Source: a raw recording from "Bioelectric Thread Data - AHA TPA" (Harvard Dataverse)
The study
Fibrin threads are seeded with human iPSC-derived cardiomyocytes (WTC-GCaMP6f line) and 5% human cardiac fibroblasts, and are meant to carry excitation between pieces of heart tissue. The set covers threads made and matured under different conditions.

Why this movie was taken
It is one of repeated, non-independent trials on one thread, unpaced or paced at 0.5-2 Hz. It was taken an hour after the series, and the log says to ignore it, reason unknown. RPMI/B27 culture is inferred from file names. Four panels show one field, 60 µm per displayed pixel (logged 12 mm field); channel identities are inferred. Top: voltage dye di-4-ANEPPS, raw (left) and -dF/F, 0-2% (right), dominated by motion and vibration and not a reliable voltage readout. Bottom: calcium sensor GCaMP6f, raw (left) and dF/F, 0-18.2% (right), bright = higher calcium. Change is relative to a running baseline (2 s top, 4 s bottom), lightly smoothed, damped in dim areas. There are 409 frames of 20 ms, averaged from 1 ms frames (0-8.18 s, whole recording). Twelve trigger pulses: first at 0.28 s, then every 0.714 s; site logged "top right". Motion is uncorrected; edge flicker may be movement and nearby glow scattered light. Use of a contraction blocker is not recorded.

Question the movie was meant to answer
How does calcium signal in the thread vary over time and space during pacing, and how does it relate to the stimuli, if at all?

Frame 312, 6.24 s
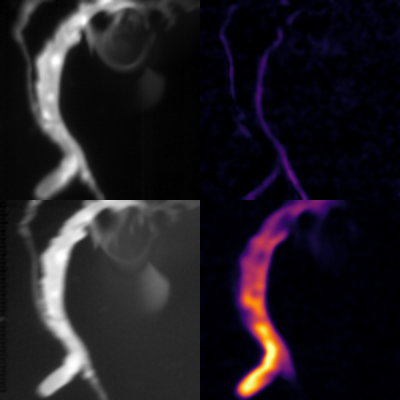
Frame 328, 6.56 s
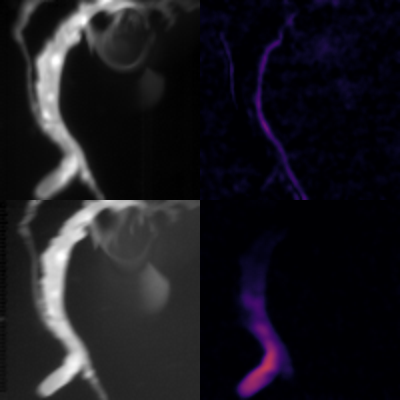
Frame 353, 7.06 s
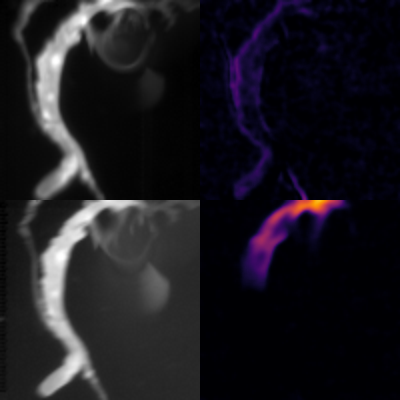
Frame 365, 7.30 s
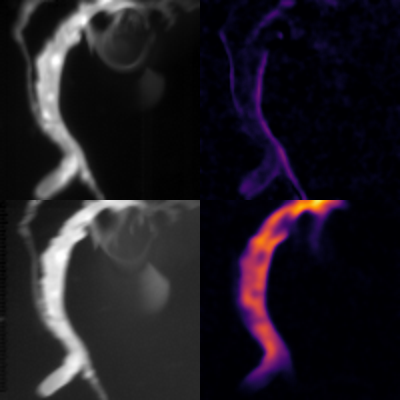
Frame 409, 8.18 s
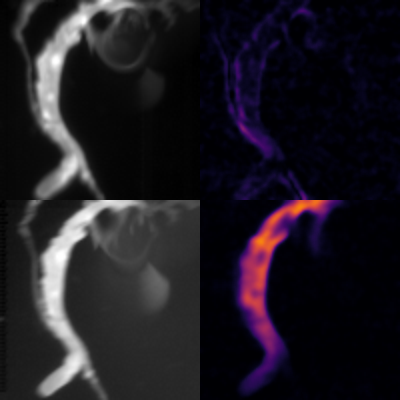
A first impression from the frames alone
A premature seventh wave breaks the steady two-pulse pattern. After five beats spaced 1.43 s apart, calcium at the top turns up again near 7.65 s, about 0.9 s after the previous onset and 0.2-0.3 s after the 7.42 s pulse. At 7.70 s it begins at the usual entry point, and by 7.94 s a new wave occupies the upper thread while the lower thread is still loaded. Delayed conduction of the 7.42 s pulse through partly recovered tissue would fit the usual entry point and the patch's prompt response. A spontaneous focus or re-entry outside the field would also fit.

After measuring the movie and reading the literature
Late extra wave in a paced heart thread
A lab-grown heart-muscle thread that had been answering every second electrical pulse sent out one extra wave about 0.2 s after a pulse of the kind it had been ignoring, most likely a late answer from tissue that had only partly recovered.

What cannot be tested comes first. There is one event in one of five movies of one thread, voltage is unreadable, the electrode is out of view, and no sibling available was in a 2:1 state. The wave is seen; its cause is inferred.

The wave is real. Five of five observed entry onsets follow alternate pulses by 11-14 ms. The next comes after 0.927 s instead of 1.428 s, 0.227 s after the 7.42 s pulse; it is the only wave to follow any of six such odd pulses. It enters at the usual edge and runs down the shaft while the lower thread is still loaded; the movie ends as it reaches the fork. Averaging to 20 ms, gamma and the running baseline could not create it: it is present in unsmoothed raw fluorescence, with turning points moving from 0.14 to 0.20 s along the top. Projection matters only in that tissue beyond the edge or below the surface is hidden. The excerpt does hide what followed.

The delay is mostly in place within 1-2 mm of the entry, the upstroke is half as steep, and farther down slowing is modest. An impulse leaving partly recovered muscle would look like this. Recovery at the entry was also moving: the 25% fall came 108 to 44 ms after successive odd pulses at x=137 and 128 to 86 ms at T, but 347 to 338 ms mid-thread. Bleaching does not explain it.

Several results weaken the causal story. The 1.1 and 1.6 Hz siblings drift too, more slowly, without an extra beat. The step between the last failed pulse and the successful one is 6-13 ms by one method and 3 ms or none at T by another. Earlier odd pulses left no partial response, and nothing at the entry answered 7.42 s promptly. A 0.14-0.16 s delay therefore needs a hidden slow path.

I favour delayed capture (about 65%). A triggered beat on the falling transient is the main rival (about 18%), weakened because longer transients before it gave none. A focus beyond the edge (about 12%) fits less well with two unpaced beats that both began mid-thread, although the preparation changed afterwards. Re-entry is possible but unsupported.

The record does not mention it and no paper from the group was found. The nearest opened paper measures refractoriness and restitution in ring tissues (PMC6946709). What remains new is a single mapped example of a classical behaviour, in an acquisition marked to be ignored. Stepped premature pulses with the electrode in view would decide it.

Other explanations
1. Afterdepolarisation or triggered beat at the entry on the falling phase of a long transient. About 18%. For: it starts where decay is earliest, transients there are long (half-width about 0.79 s against 0.55 s at 1.1 Hz, a check, partly because the response interval is longer), no prompt response to the pulse. Against: five earlier, longer transients gave none; such beats are usually favoured by lengthening (established knowledge). Not tested: no voltage.
2. Spontaneous focus beyond the right edge. About 12%. For: the edge is out of view, and side pieces do flash independently (top-right patch about 2.15-2.6 s, left filament about 3.3-3.9 s). Against: 2 of 2 unpaced beats started mid-thread, but the preparation had changed in the hour between.
3. Re-entry or echo through unseen tissue. About 4%. For: field is cut at the entry. Against: lower thread still loaded, no returning wave or loop seen.
4. Artefact. Under 1%.

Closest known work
Nearest opened: PMC6946709 (passages), ring-shaped human stem-cell heart tissues. Same: point pacing, premature stimuli, APD and CV restitution, refractory period by loss of capture. Differs: no long-latency capture or 2:1 breakdown in the passages read; ventricular refractory period about 240 ms. Left as new: one optically mapped delayed wave ending a 2:1 run in a thread.
PMC7031392 (passages opened): iPSC-cardiomyocyte rings, restitution of speed and duration. Same: restitution in hiPSC tissue. Differs: circulating waves and modelling, not paced 2:1.
PMC6004416 (passages opened): stem-cell cardiomyocytes on fibrin microthreads, calcium conduction 3.7-24 cm/s. Same: scaffold and readout. Differs: no pacing block or premature beats in the passages read.
PMC6431403 (passages opened): EADs in LQT1 iPSC-cardiomyocytes; bears only on rival 1.
Wenckebach and 2:1 responses and latency growth with prematurity are textbook (established knowledge). Searches 10, 13, 17, 18, 19, 21 and 22 gave no engineered-tissue match among their listed results.

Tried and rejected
- Drift as bleaching: a simulation with constant shape and the measured amplitude decline gives +2.6 ms/beat, the wrong sign; envelope correction changes nothing. Its overall main-movie slopes (-21 to -26 ms/beat) are NOT used, because the truncated fifth beat inflates them.
- Drift as unique to this movie: rejected, milder drift in 2 of 2 paced siblings.
- Partial responses to odd pulses 1-5: none above noise, while the same comparison detects the sixth.
- Spontaneous 1.43 s rhythm by coincidence: rejected, latency stays within 3 ms over five beats.
- Pacing starting with the first recorded pulse: unlikely, waves of the right phase are in progress at t=0 in all three paced movies.
- Voltage traces unusable at the entry. Fork values in the premature map are end-of-record errors. Blocks with x>147 too dim to time.

